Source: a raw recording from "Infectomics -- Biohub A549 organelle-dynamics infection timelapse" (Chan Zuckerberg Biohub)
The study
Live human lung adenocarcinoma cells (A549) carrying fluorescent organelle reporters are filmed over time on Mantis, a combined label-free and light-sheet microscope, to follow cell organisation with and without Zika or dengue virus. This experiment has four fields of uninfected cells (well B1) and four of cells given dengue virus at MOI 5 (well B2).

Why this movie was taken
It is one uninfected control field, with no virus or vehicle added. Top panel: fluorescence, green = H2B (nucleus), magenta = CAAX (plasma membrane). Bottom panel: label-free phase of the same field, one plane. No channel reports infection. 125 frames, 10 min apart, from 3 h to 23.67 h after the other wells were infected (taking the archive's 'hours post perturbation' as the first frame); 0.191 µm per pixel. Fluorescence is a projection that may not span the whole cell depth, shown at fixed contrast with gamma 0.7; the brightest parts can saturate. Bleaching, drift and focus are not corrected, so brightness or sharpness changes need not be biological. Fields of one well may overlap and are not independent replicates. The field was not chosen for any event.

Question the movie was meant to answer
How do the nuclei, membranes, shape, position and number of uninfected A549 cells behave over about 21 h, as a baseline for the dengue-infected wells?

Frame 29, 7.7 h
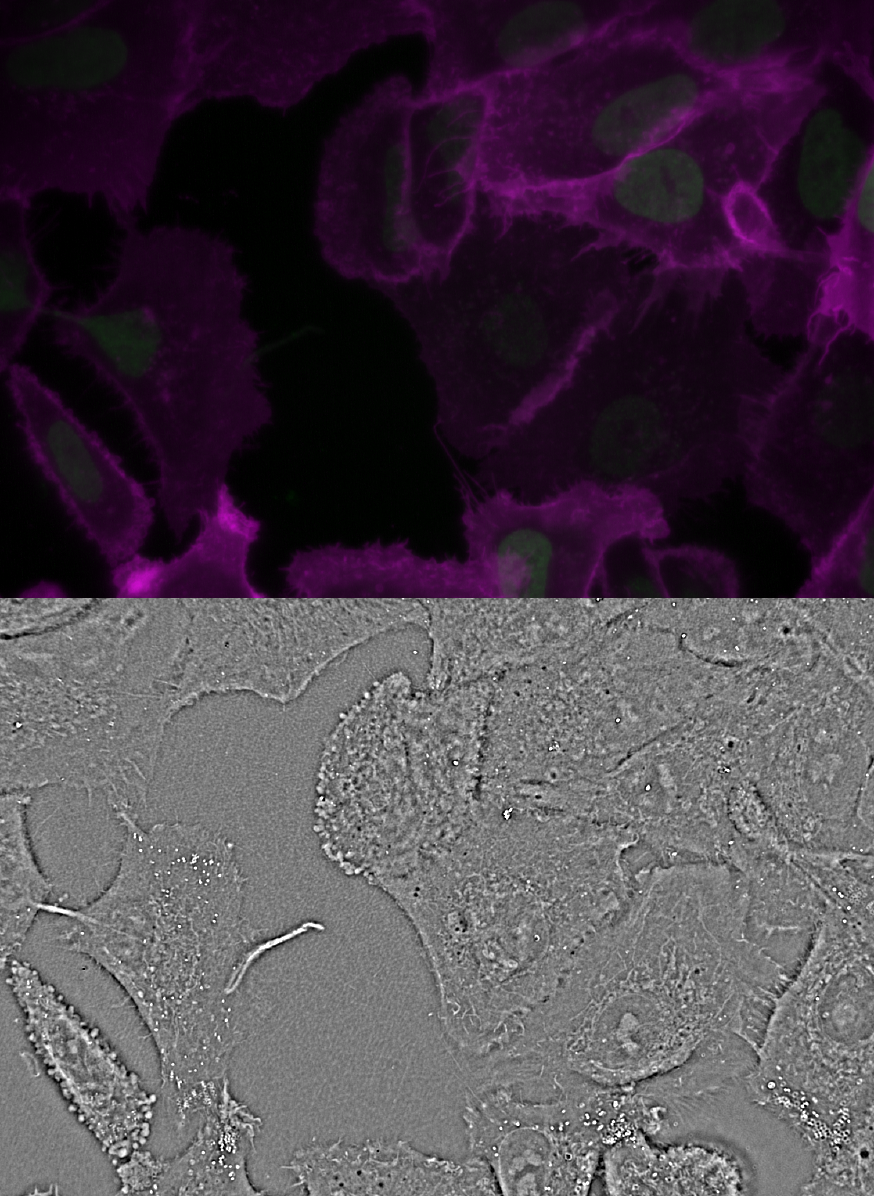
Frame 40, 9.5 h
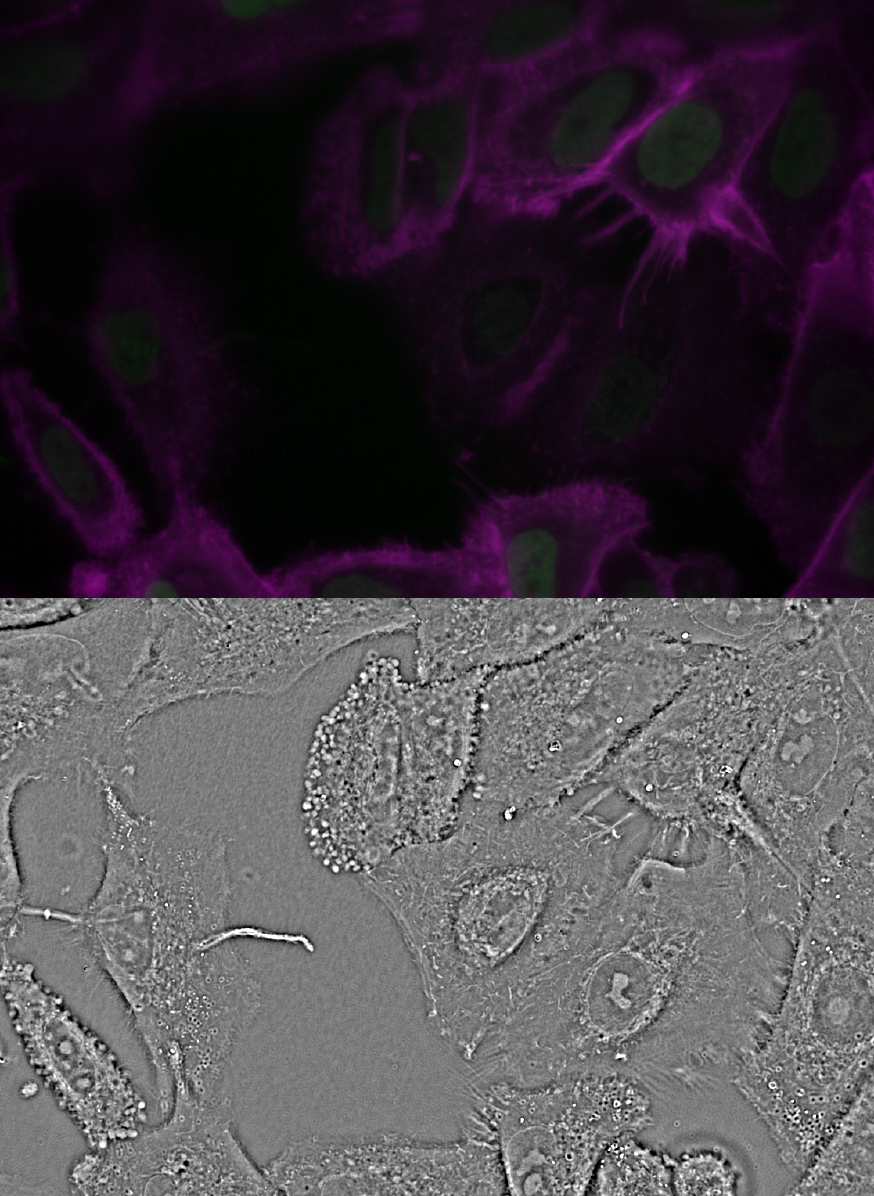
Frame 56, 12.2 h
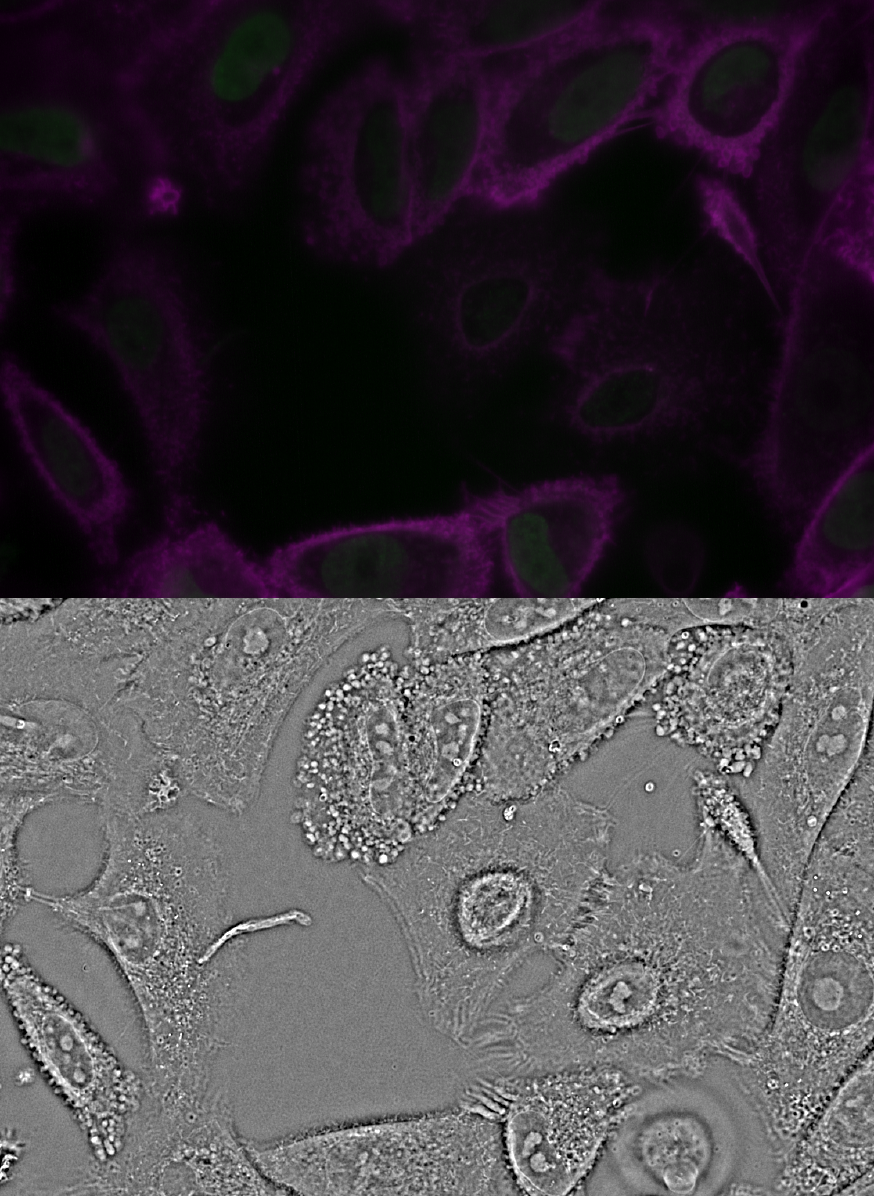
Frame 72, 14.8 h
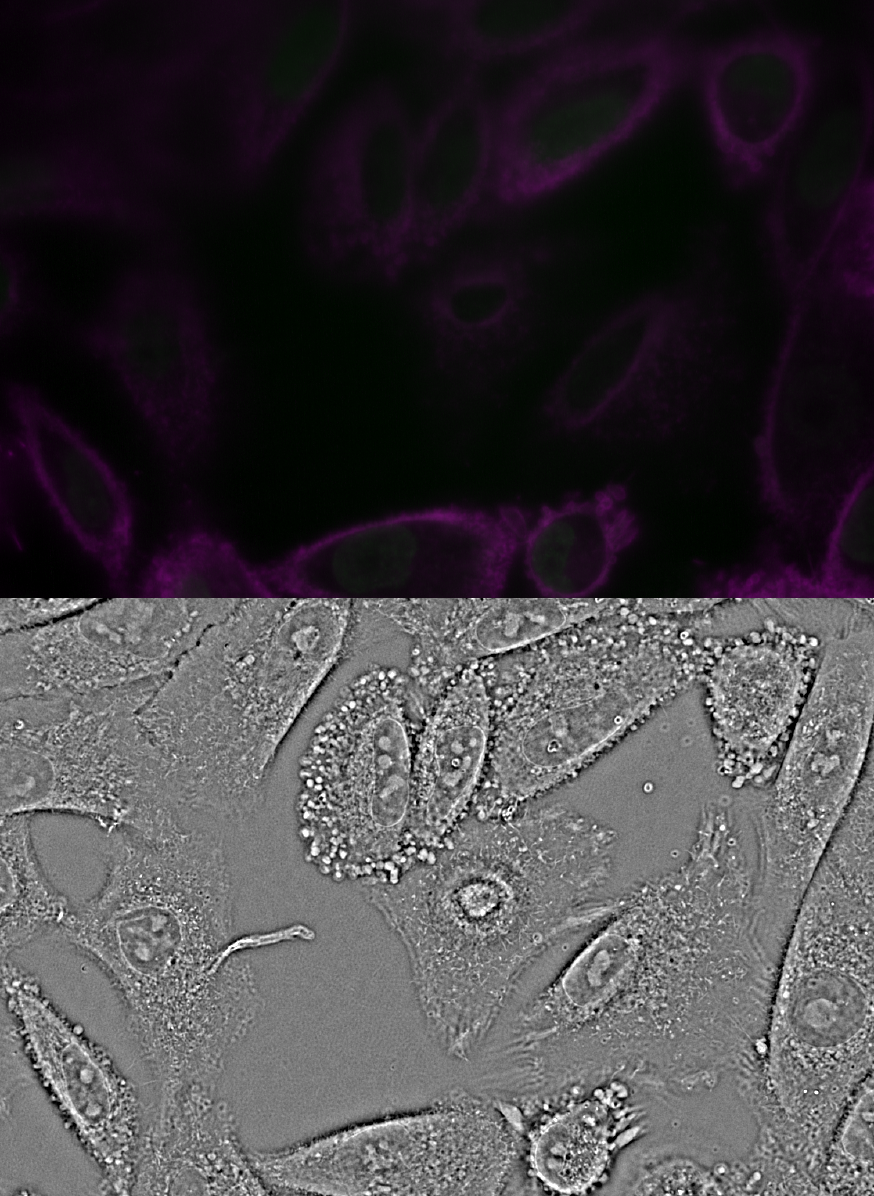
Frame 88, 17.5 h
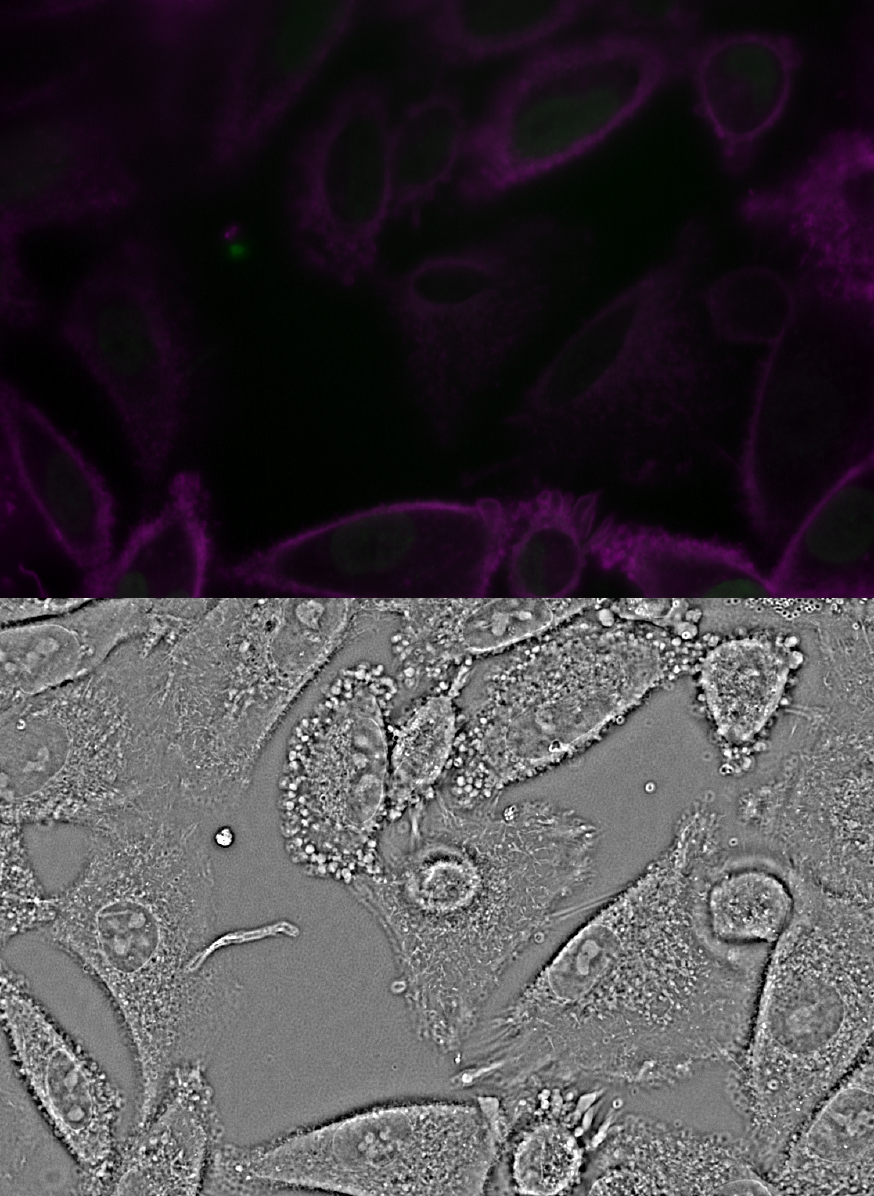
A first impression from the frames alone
A retraction tether ends on a neighbour, whose nucleus points along it and turns as it fails. Seen: at 10.0-10.7 h the retraction fibres merge into one tether running to the flat neighbour's perinuclear zone, and that cell's nuclear outline (CAAX-free oval, also in phase) is narrow and points along it. As the tether thins (11.2-11.8 h) and is lost (about 12.2 h), the oval turns toward a flatter angle, then tilts and lengthens again by 14.2 h while the two flat cells part. A bright CAAX dot sits at the tether's neighbour end at 11.2-11.8 h. Inference: the tether may be anchored on a living cell, so one cell's rear retraction could load another's nucleus and leave membrane on it. It could equally lie over the neighbour while stuck to substrate, or the nucleus could be turning by itself.

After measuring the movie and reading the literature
Nucleus beside a neighbour's tether turns; cause untested
In one cancer cell, the nucleus beside a neighbour's trailing membrane strand turned faster once the strand broke, but it had already been turning, and earlier turned just as fast before the single strand existed, so one example cannot show that the strand moved it.

The tests this claim needs come first: recoil at seconds resolution, the anchor's height, and cutting such tethers could not be run. The timing test came out mixed, and there is one tethered cell and one control.

What is seen is clear. A bright A549 cell withdraws from two flat neighbours. Its fingers, already lying over the lower neighbour, become retraction fibres and by frames 45-47 a single strand ending beside that neighbour's nucleus. The strand thins from 48, is in pieces by 52-54 and gone by 57-58. At frame 45 the nucleus is narrow and parallel to the strand's lower part; its outline swings to 11 degrees by frame 60 and back to about 50 by 73.

Against the tether as driver: the nucleolus, a landmark inside the nucleus, turned 39 degrees one way in frames 16-34 and reversed near 36, before the single strand. Turning in frames 24-34 was about as fast as after the break. The untethered flat cell turned the same way and had the same angle at frame 45. Nuclei shrank in projection in 34 of 40 tracks over these hours, and turns of 25 degrees or more in 90 minutes were picked up in 3 of 4 other movies. This nucleus was most elongated later, with no tether.

For the tether: the nucleus moved about 10 µm towards the strand until frame 47 and 6 µm back by 60. Its area fell to 0.59 of its start by 47 (control 0.90), aspect ratio rose to 2.06 (control 1.45), and most of its turn came after 47 (42 degrees; control 12). The outline sped up at frame 51 and the control did not. The nucleolus also sped up after 51, from about -1.4 to -3.1 degrees per frame (arithmetic on); a split at 47 hides this. A pull and release would look like this, but so would contraction and re-polarisation of a cell losing its upper contacts.

The projection cannot say whether the strand sits on, under or merely across the neighbour, and nuclear tilt in depth can mimic reshaping. The bright CAAX dot appears about 4 µm from the strand, meets its end at 51-52 and reaches the nuclear rim; its origin is untested.

No source paper exists. Uptake of retraction-fibre vesicles by neighbours and nuclear rotation in an epithelial line are known. The new part is only the coincidence of fibre rupture with changed nuclear motion in one cell. I judge independent turning likelier, with a modest pull left open.

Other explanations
(a) The tether is anchored on the living neighbour and pulls its perinuclear region; release lets the nucleus fall back and turn. About 25%. For: about 9.6 µm of centroid travel towards it (frames 31-47), about 5.7 µm back by 60, starting as the strand thins; faster outline and nucleolus turning from 51; the neighbour's edge seems drawn to the strand base. Against: nearly stationary tip in 41-46; movement begins before the single strand; no recoil resolvable at 10 min; one case.
(b) The strand lies over or under the neighbour, stuck to substrate, and the timing is coincidence. Part of the best explanation; the projection cannot separate it.
(c) Neighbouring forces other than the tether (loss of the upper border with the donor, the other flat cell pulling away) reshape it. About 10%, overlapping the best explanation.
(d) Drift, bleaching, projection or segmentation artefact for the whole event: under 5%. Bead, phase and nucleolus agree; frames 61 and 72 are bad segmentations.
(e) The dot: donor membrane carried inward (about 45%), recipient's own ruffle or macropinosome (about 35%), debris (about 20%). A dark phase vacuole moves the same way. Donor identity cannot be read from one CAAX colour.

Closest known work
Nearest opened: PMC11473597 (selected passages of a migrasome review). Same: vesicles from retraction fibres can be engulfed by or stick to neighbours. Differs: nuclear turning is not in the passages read, and this dot is not first seen on the fibre. PMC6237597 (opened; selected passages, Caco-2 hypothesis paper). Same: rotational motion of nuclei, attributed to actomyosin. Differs: epithelial monolayer, no tether in the passages read. Abstract only: PMC7596055 (stretch and release affect nuclear orientation and elongation in epithelial cells; whole-substrate stretch), PMC4177564 (nuclear shape follows spreading), PMC9616887 (filopodia pull on overlying epithelial vertices), PMC5557494 (claudins cross-endocytosed by neighbours). What is left as new is only the coincidence, in one cell, of a foreign retraction fibre's rupture with changed nuclear motion; causation is untested. No paper found in these searches reports it.

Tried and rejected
My first reading, that internal rotation kept one rate through tether failure, was withdrawn: it holds only for a split at frame 47, not at 51. The nucleolus also becomes less elongated (aspect ratio 2.4 to about 1.6), which weakens its angle. Alignment as tether-specific: rejected, the control has the same angle at frame 45. Dot as the tether's end: rejected at first appearance. Ridge tracing after frame 51 jumped to other structures and was not used. A check rotation maxima near 90 deg include poor outlines or low-aspect nuclei, so the stricter a check was used. Projection: the strand's apparent end over the neighbour could be overlap in depth; nuclear area, aspect and outline changes could include rounding or tilting in depth. One phase plane shows the nucleolus and turn independently but does not fix anchor height. Frames were consecutive for key measurements, so excerpting did not create the timing; the other-movie search was sampled. Bleaching and focus affect brightness, so tether fading is not a force measure.

